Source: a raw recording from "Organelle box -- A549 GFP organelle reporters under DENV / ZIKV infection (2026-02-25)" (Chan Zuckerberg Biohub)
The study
Live A549 human lung adenocarcinoma cells, each well carrying one GFP-tagged organelle marker, were imaged in 3D every 6 h on a spinning-disk confocal in two uninfected wells, one Dengue-infected and one Zika-infected well. The collection allows organelle markers and label-free cell appearance to be compared across conditions; this marker has 36 fields (18 uninfected, 9 per virus).

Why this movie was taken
It is one uninfected control field, well B2, not chosen for what it shows. Left: GFP-tagged MAP1LC3B, a marker for autophagosomes, as the archive's maximum projection, which may not span the cells' whole depth; reduced in size, gamma 0.7, fixed contrast, brightest parts can saturate. Right: label-free phase reconstructed from brightfield, one plane of the same field. 0.352 µm per pixel. Only 4 frames, at 0, 6, 12 and 18 h after the first frame; cells can move, divide or detach unseen between them. No virus was added here. There is no infection channel, and the machine-predicted nucleus and membrane channels are not shown. No correction for bleaching, drift or focus was added. Fields of one well may overlap and are not independent replicates.

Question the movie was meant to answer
Without virus, how do the MAP1LC3B signal and the cells' number, shape and position compare across the four time points, as a baseline for the infected wells?

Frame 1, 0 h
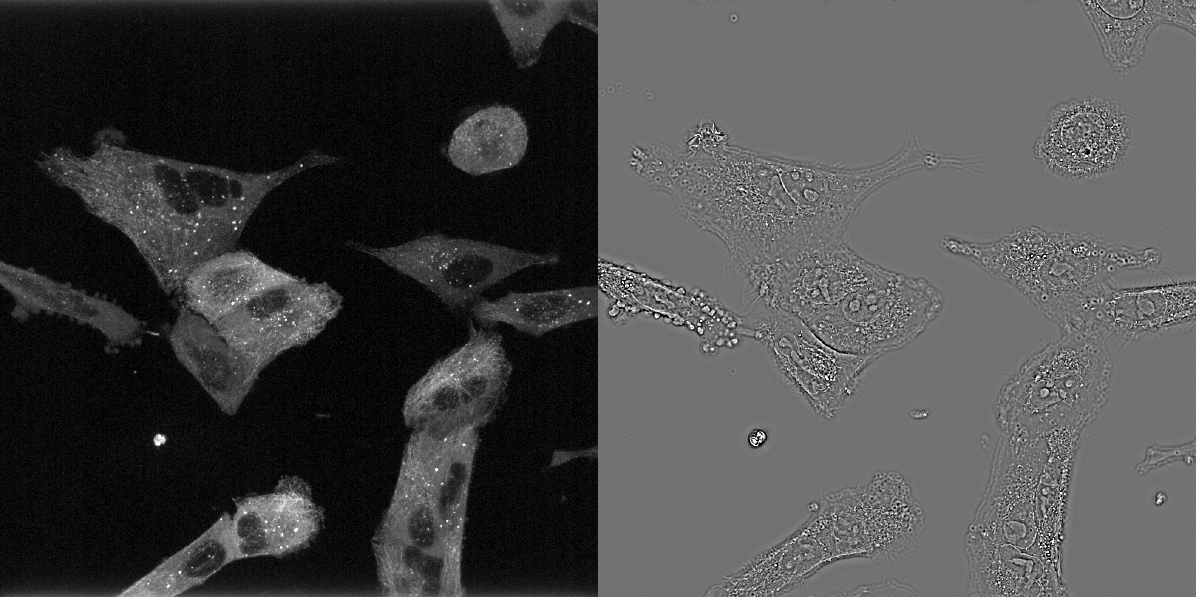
These A549 lung adenocarcinoma cells carry GFP-tagged MAP1LC3B, which reports two pools of one protein. Known biology: cytosolic LC3B-I is conjugated to phosphatidylethanolamine when autophagy machinery builds a phagophore, and this LC3B-II stays on the autophagosome until lysosomal fusion, where the inner pool is degraded. Puncta therefore mark a balance between formation and clearance, and their number alone cannot give flux. Dengue and Zika are known to perturb this pathway, so these virus-free cells show how much it varies by itself.

At the start, most cells hold LC3B mainly as a diffuse cytoplasmic pool that leaves the nuclei darker, with scattered bright puncta, often near the nucleus, that are probably autophagosomes or autolysosomes, though some could be tag aggregates. This fits basal autophagy. Fine fibres in several cells probably reflect LC3's known binding to microtubules (PMC2843706); in one they converge between dark nuclear lobes, which could be separate nuclei or one folded nucleus. Expression and puncta number differ between neighbours.

The culture is sparse: spread, spindle-shaped and ruffling cells sit in small groups beside open substrate. One rounded cell stands alone, either poorly spread or rounding up, and a dim, elongated cell carries surface blebs, suggesting stress or retraction, so uninfected cells already vary in health.

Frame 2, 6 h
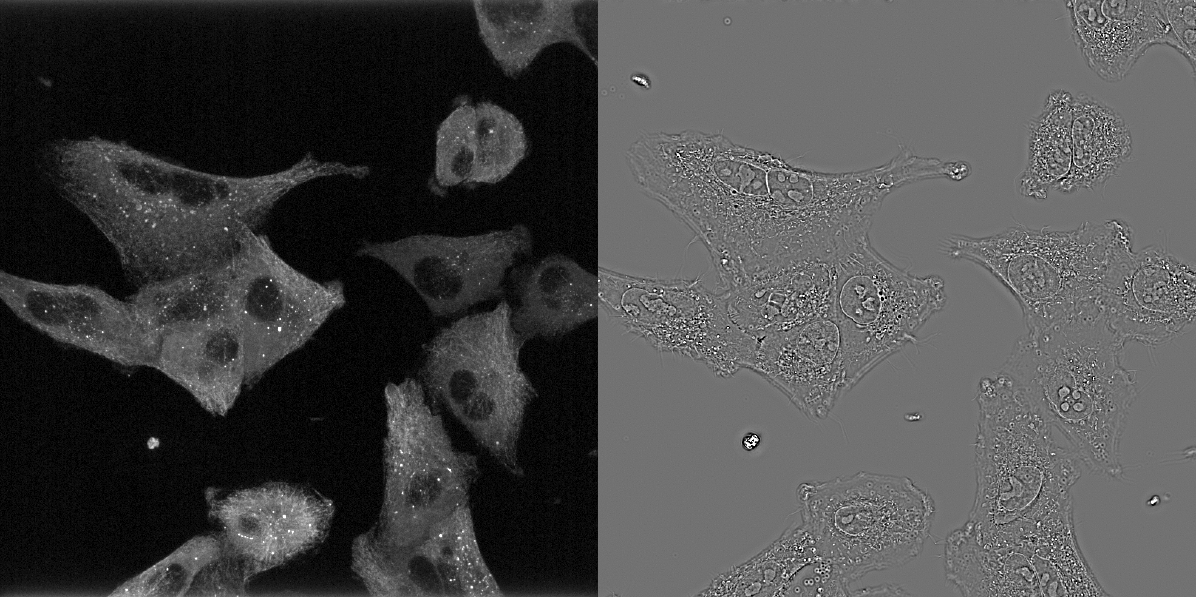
Over six hours these uninfected cells spread, migrate and apparently divide while autophagy stays at a basal level. The lone rounded cell has been replaced by two closely apposed cells with a clear seam and a nucleus each, most likely daughters. It was therefore probably preparing to divide rather than poorly spread, though mitosis itself fell between frames. The blebbed cell, if it is the same one, has spread smoothly and joined the central group, so its blebbing was reversible and not a commitment to death.

LC3B remains mostly cytosolic with scattered puncta. The triangular cell to the right of the central group shows fewer, while others keep many, so formation and clearance shift cell by cell, although focus or bleaching could contribute to the dimming of some cells. One cell at the bottom has spread radially, with LC3B fibres fanning outward and puncta lined up beside its nucleus, perhaps along microtubules. Its neighbours rearrange too: the upper cell of the column has pulled away, leaving open gaps, and the large multinucleate cell persists.

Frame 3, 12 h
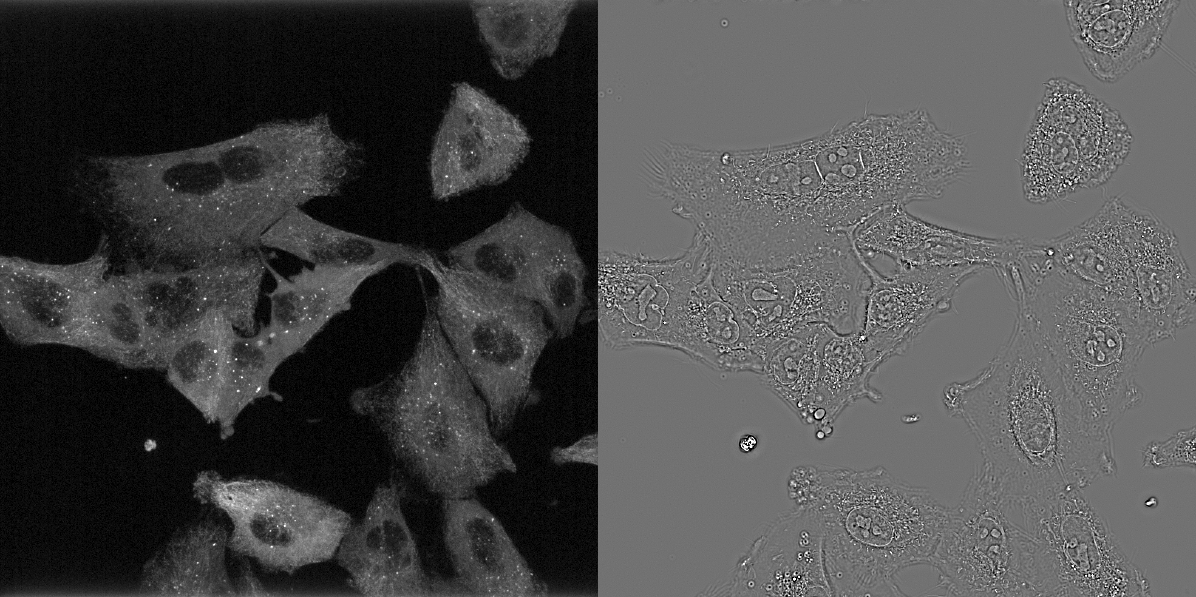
Over this interval the virus-free cells keep migrating and making contacts, and probably divide, while most LC3B stays in the basal, cytosolic pattern. The central group now shows about seven nuclei where about four were clear before, suggesting division, although arrivals between frames cannot be excluded. Two of its cells stretch thin, one reaching the right-hand group through a narrow bridge, while strands span new gaps behind them, probably adhesions resisting separation. The large multinucleate cell has withdrawn its long tail into a broad, ruffled edge.

The presumed daughters no longer show a clear seam. They may overlap, or the furrow may have regressed to leave one binucleate cell. The lost seam is weak evidence for either, because two right-hand cells that were apart at 6 h now touch without a visible border too.

The column cell has moved up beside its neighbour and spread; it holds about as many detectable puncta as before, but they are dimmer and more dispersed. The radial cell has elongated, lost its line of puncta and carries fewer, and the large cell's puncta have thinned out. Spreading and some bleaching can lower signal and detectable puncta together, so this shared thinning does not show reduced autophagy, and flux remains unknown.

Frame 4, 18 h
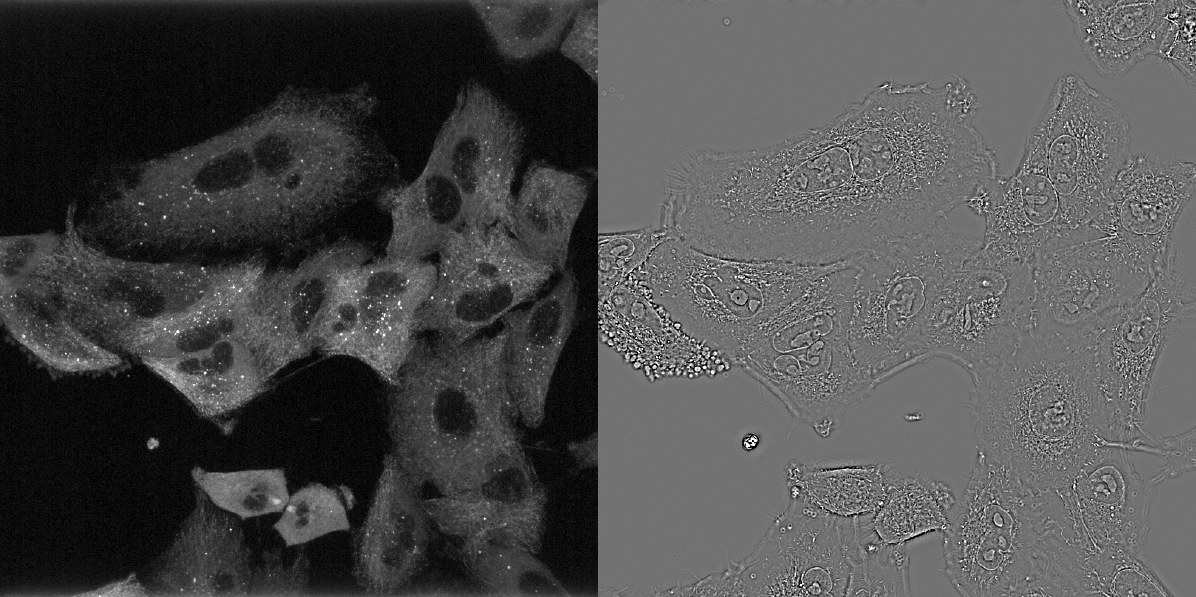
Over this interval, the uninfected cells divide and knit into a more continuous sheet, while LC3B stays mostly cytosolic and grows dimmer in the cells that spread most. The bright radial cell at the bottom has given way to two small cells joined at a point, most likely daughters in late cytokinesis; their cytoplasm is nearly as bright as that cell's was, which supports the lineage. Their other puncta are few and dim, but each holds one compact LC3B-rich body about 2 µm wide, set back from the contact. The signal dips at the contact itself, so these are more likely clustered vesicles or tag aggregates beside the bridge than LC3B on bridge microtubules.

The central and right-hand groups now meet along a broad front, and their free edge forms a smooth arc, suggesting tension between anchored points. The large multinucleate cell has spread further, roughly from 2,700 to 3,800 µm², and still meets the central group through a thin lamella almost empty of LC3B, while also reaching the right-hand group. The presumed daughters have probably joined the top of the right group. Two nuclei lie there close together with no seam, which would fit binucleation, but neighbouring cells could be confused for them.

One central cell with small extra nuclear bodies holds clustered bright puncta. The neighbour below it to the left has several nuclear bodies and many puncta too, whereas the large cell has one small extra body and sparse puncta. The column cell's puncta are now sparser and fainter. Prominent blebs line one cell at the left edge, so stress-like behaviour also recurs without virus.

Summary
In these virus-free A549 cells, GFP-LC3B is mostly a cytosolic reserve. Known biology: a fraction is lipidated onto forming autophagosomes and is partly degraded after lysosomal fusion, so puncta reflect formation minus clearance. At 0 h, scattered puncta over a diffuse pool fit basal autophagy, and fine fibres in several cells suggest microtubule association. The sparse cells then remodel far more than the LC3B pattern does. By 6 h the blebbed cell at the left has spread, if it is the same one, and the lone rounded cell has become two apposed cells with a seam. By 12 h cells stretch between groups, and the seam is no longer clear. By 18 h the central and right-hand groups have joined, the large multinucleate cell has spread very thin while keeping contact with them, and two small cells sit joined at the bottom, probably just divided. Puncta differ strongly between neighbours throughout, ending bright and clustered in one central cell but faint in the large cell below the right-hand group. This variation sits on a mild shared thinning of the signal as cells spread; flux was not measured.

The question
The movie answers this partly. All four frames show mostly cytosolic LC3B with scattered puncta, but the baseline is not flat: mean LC3B signal per cell area falls by about a fifth from 0 to 18 h, and detectable puncta per area by about a quarter. The same dimming appears in two other uninfected fields checked, one from each well (about 17% and 26%); puncta per area also end lower there, less steadily. The field's total puncta do not fall, because the LC3B-positive area rises from about 32% to 59%. Cell flattening and bleaching could explain much of the decline (a fluorescent fragment on the substrate also fades to under half), so it is not evidence of reduced autophagy, and infected wells should be compared at matched times. By eye, nuclei in view go from about 16 or 17 at 0 h to 19 or 20 at 6 and 12 h and about 23 at 18 h, through probable division (0 to 6 h, 12 to 18 h, and possibly in the central group between 6 and 12 h) and also arrivals. Isolated or loosely joined cells become a broader, more connected sheet, clearest between 6 and 18 h, and no cell is seen to die. Six-hour gaps leave identities uncertain, and one field cannot give well-level variation or a comparison with infection.

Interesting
1. The probable daughters seen at 6 h lose their seam by 12 h, and two close nuclei without a seam lie where they may have gone at 18 h. Cytokinesis may have failed by furrow regression, but other touching cells also lack a visible border, so overlap or re-identification error is a serious alternative. Confidence is low. Imaging every 5 to 10 minutes with membrane and DNA markers would test it.

2. Each of the two small joined cells at 18 h holds one compact LC3B-rich body about 2 µm wide; the two lie about 5.5 µm apart, on either side of a contact where the signal dips. Vesicles gathered beside the bridge, or tag aggregates, fit better than LC3B on the bridge microtubules. Confidence in the paired bodies is high, in their nature low. Tubulin, centrosome and midbody co-staining, plus a lipidation-deficient LC3B mutant (G120A), would separate these.

3. The central cell with small extra nuclear bodies at 18 h has unusually bright, clustered puncta. If the bodies are micronuclei, chromosome missegregation may accompany altered autophagy, but extra nuclear bodies also appear in the large cell, whose puncta are sparse, so the link is not consistent even here. Confidence is very low. DNA, lamin and LAMP1 staining across many cells, with and without bafilomycin, would test the link and distinguish more formation from blocked clearance.

